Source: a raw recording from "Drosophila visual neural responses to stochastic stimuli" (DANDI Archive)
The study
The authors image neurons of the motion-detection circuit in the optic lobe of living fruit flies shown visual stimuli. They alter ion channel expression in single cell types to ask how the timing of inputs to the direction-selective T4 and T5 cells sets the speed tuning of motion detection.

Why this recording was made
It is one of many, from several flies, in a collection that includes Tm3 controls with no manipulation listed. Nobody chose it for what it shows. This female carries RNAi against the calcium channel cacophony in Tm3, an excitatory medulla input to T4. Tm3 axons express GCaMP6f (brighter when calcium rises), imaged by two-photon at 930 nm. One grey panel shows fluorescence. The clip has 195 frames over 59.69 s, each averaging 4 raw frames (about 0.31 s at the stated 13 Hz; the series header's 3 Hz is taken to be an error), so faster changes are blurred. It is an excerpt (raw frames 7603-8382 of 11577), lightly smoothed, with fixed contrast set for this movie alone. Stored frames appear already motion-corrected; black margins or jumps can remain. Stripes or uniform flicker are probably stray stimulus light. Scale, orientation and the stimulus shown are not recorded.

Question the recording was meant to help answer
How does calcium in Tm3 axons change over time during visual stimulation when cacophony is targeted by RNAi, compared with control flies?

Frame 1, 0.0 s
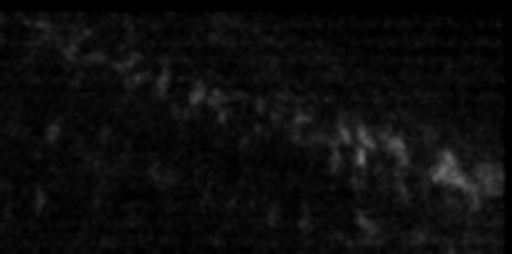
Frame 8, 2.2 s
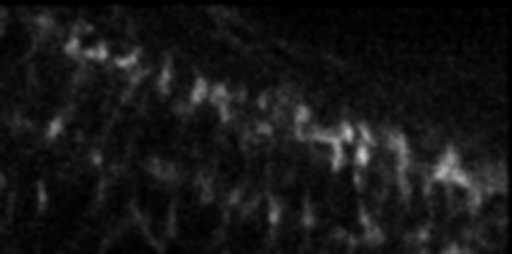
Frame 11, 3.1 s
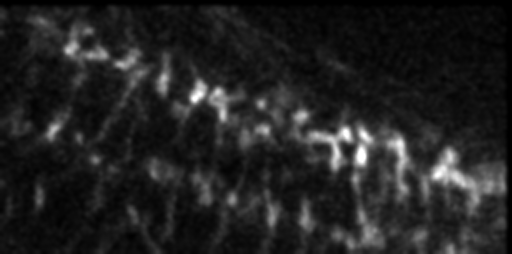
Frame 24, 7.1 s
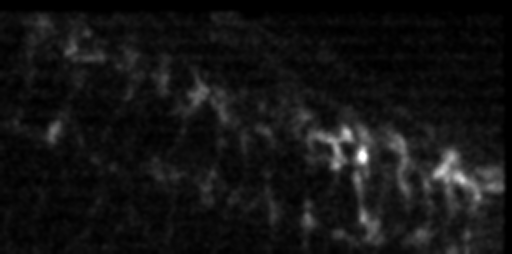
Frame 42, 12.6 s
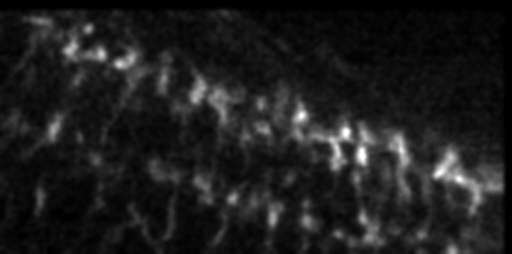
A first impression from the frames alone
ON neurons are excited when apparent stray stimulus light is weaker: the drive may be a contrast or noise epoch rather than a brightening. Seen: horizontal background stripes are strong in the troughs (for example 10.2, 20.3, 28.9, 39.1, 49.2 s) and weak in the bright periods. Known: Tm3 responds to brightness increments, so if stripe strength follows screen brightness, excitation would be expected when stripes are stronger, not weaker. The notes use the stripes as a timing cue and call the falls a darkening without facing this opposite sign. Inference: the screen may alternate about every 5 s between a steady, perhaps grey, display (regular stripes) and a moving or stochastic pattern (stripes averaged out). Rectified Tm3 responses to its bright transients would then give the jagged plateau. The dandiset title mentions stochastic stimuli, but the stimulus shown here is not recorded. At 30.5 s the stripes look weaker than at 28.9 s although the array has not risen, so their exact lead needs measuring.

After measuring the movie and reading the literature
Fly neurons seem driven by flicker, not brightening
Stray light leaking into the recordings suggests that the display alternated about every 5 seconds between a steady and a rapidly fluctuating light, and in this fly the Tm3 cells were brighter in all six fluctuating periods, as expected for cells that respond to brief brightenings.

What could not be tested comes first: no stimulus log, photodiode or raw frames exist here, and the source paper could not be opened. The stimulus is inferred from light leaking into the image.

Tm3 is an ON cell, excited by increases in light. The first reader saw that background stripes were strong when Tm3 was dim and weak when it was bright, and proposed that the bright periods are flicker or contrast epochs. The stripe observation holds. In the main movie stripe power falls about 48-fold, and artificial stripes added to the bright frames were always recovered, so tissue did not hide them. Calcium in 6 of 6 no-stripe epochs exceeds every stripe epoch, following the switch by about 0.6 s.

The phrase 'stray light is weaker' does not hold. Background is 1.18 times higher in the main movie's no-stripe epochs. What changes is the time course: regular stripes give way to broadband fluctuation, with higher background jitter in 6 of 6 epochs. The stripes have nearly the same size in bright and dark pixels in 5 of 6 movies, so they are added light or signal rather than tissue fluorescence. Their roughly 177 Hz rate is near the 180 Hz of a projector used in another Tm3 study, which suggests, but does not prove, a projector showing grey.

The light alternation is clear in 5 of 6 movies and weak in the sixth (147). Calcium follows it in 4 of 6: all three RNAi flies and control 303, but not controls 310 or 147. The claim about excitation is limited to those four.

Three results count against the simple reading. Mean background is matched only in controls 310 and 303 (0.97, 1.06); in the three RNAi movies it is 1.18-1.63, so some rise in mean light is not excluded there. A direct sign of increment responses, stray light preceding Tm3 by one frame, appears in four movies (r 0.28-0.38, uncorrected) but not in the main movie (0.01) or 090 (0.09). And random noise cannot be told from other fast flicker or motion at this resolution.

Averaging and display scaling are the same in both states and cannot create the alternation, and frame-to-frame motion is similar.

The nearest paper opened, PMC10256145, images the same terminals with grey and stochastic stimuli, and the dataset is titled as responses to stochastic stimuli. What is left is a technical point: stray light can partly replace a missing stimulus log. A larger plateau in RNAi flies is only a lead from three against three flies.

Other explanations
1. Full-field brightening for 5 s. For: higher background in 3 of 3 RNAi movies, 6 of 6 epochs each. Against: 0.97 and 1.06 in controls 310 and 303, whose 10th-percentile background falls (0.0294 to 0.0189; 0.0141 to 0.0099); steady bright light does not explain the added broadband fluctuation. About 5% as a plain step; fluctuation with some rise in mean is not excluded (about 20%).
2. Darkening excites Tm3. Against: background does not fall with calcium; signal is low in the apparently dark end of 249. About 2%.
3. Stripes masked by brighter tissue. Against: injection recovery 100% in 5 of 6 movies (70% in 147), corner-only test, alternation in 310 without a calcium rise. Under 2%.
4. Moving or periodic pattern rather than noise. No test here separates them: 4-frame averaging and 112 rows per frame limit resolution. About 20%.
5. Electronic interference. Additive gain fits this as well as light does; against it are the 10 s gating, replacement by broadband fluctuation, and background collapse in 249. About 3%.
6. Brain motion during the stimulus. Median frame-to-frame shift is equal in both states in all 6 movies; jumps over 8 px are 0 in the main movie and 5 versus 1 in 310. Under 2% for the main movie.

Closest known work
PMC10256145 (opened, passages only), 'Contrast normalization affects response time-course of visual interneurons': the nearest paper opened. Same: two-photon GCaMP6f imaging of Tm3 axon terminals (11.8 Hz), DLP projectors at 180 Hz, grey and stochastic stimuli, Tm3 preferring luminance increments. Different: another rig, no cacophony RNAi, noise used for receptive-field mapping or surround, no stimulus timing read from stray light in the passages seen. Left as new: only the recovery of unrecorded stimulus epochs from stray light, which is technical.
PMC7515906 (search listing only): filters for combining two-photon imaging and projected stimuli in Drosophila.
PMC9474608 (source; could not be opened).

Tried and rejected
Corner row variance rises with brightness and misled at first, because slow row fluctuation swamps the stripe band; replaced by left-right cross-spectra. Epochs defined by calcium fail in 310; replaced by stripe-defined epochs. Stripe lead from single frames rejected as scatter. Lag-0 correlation of stray light with Tm3 (0.29-0.76) not used, since optical leakage gives it too; 090 also has an unexplained -0.45 at lag +4. Jitter in the RNAi movies may include calcium leakage, so 310 and 303 carry more weight. Low-frequency row power at the dark end of 249 (2.6e-3) equals its stripe-epoch level, so it has a floor set by mean subtraction.
Processing: averaging, smoothing and fixed contrast are the same in both states and cannot by themselves make a 10 s alternation, but averaging of 4 raw frames attenuates stripes and hides faster light changes, low values are clipped, and the 60 s excerpt cannot show the full protocol.

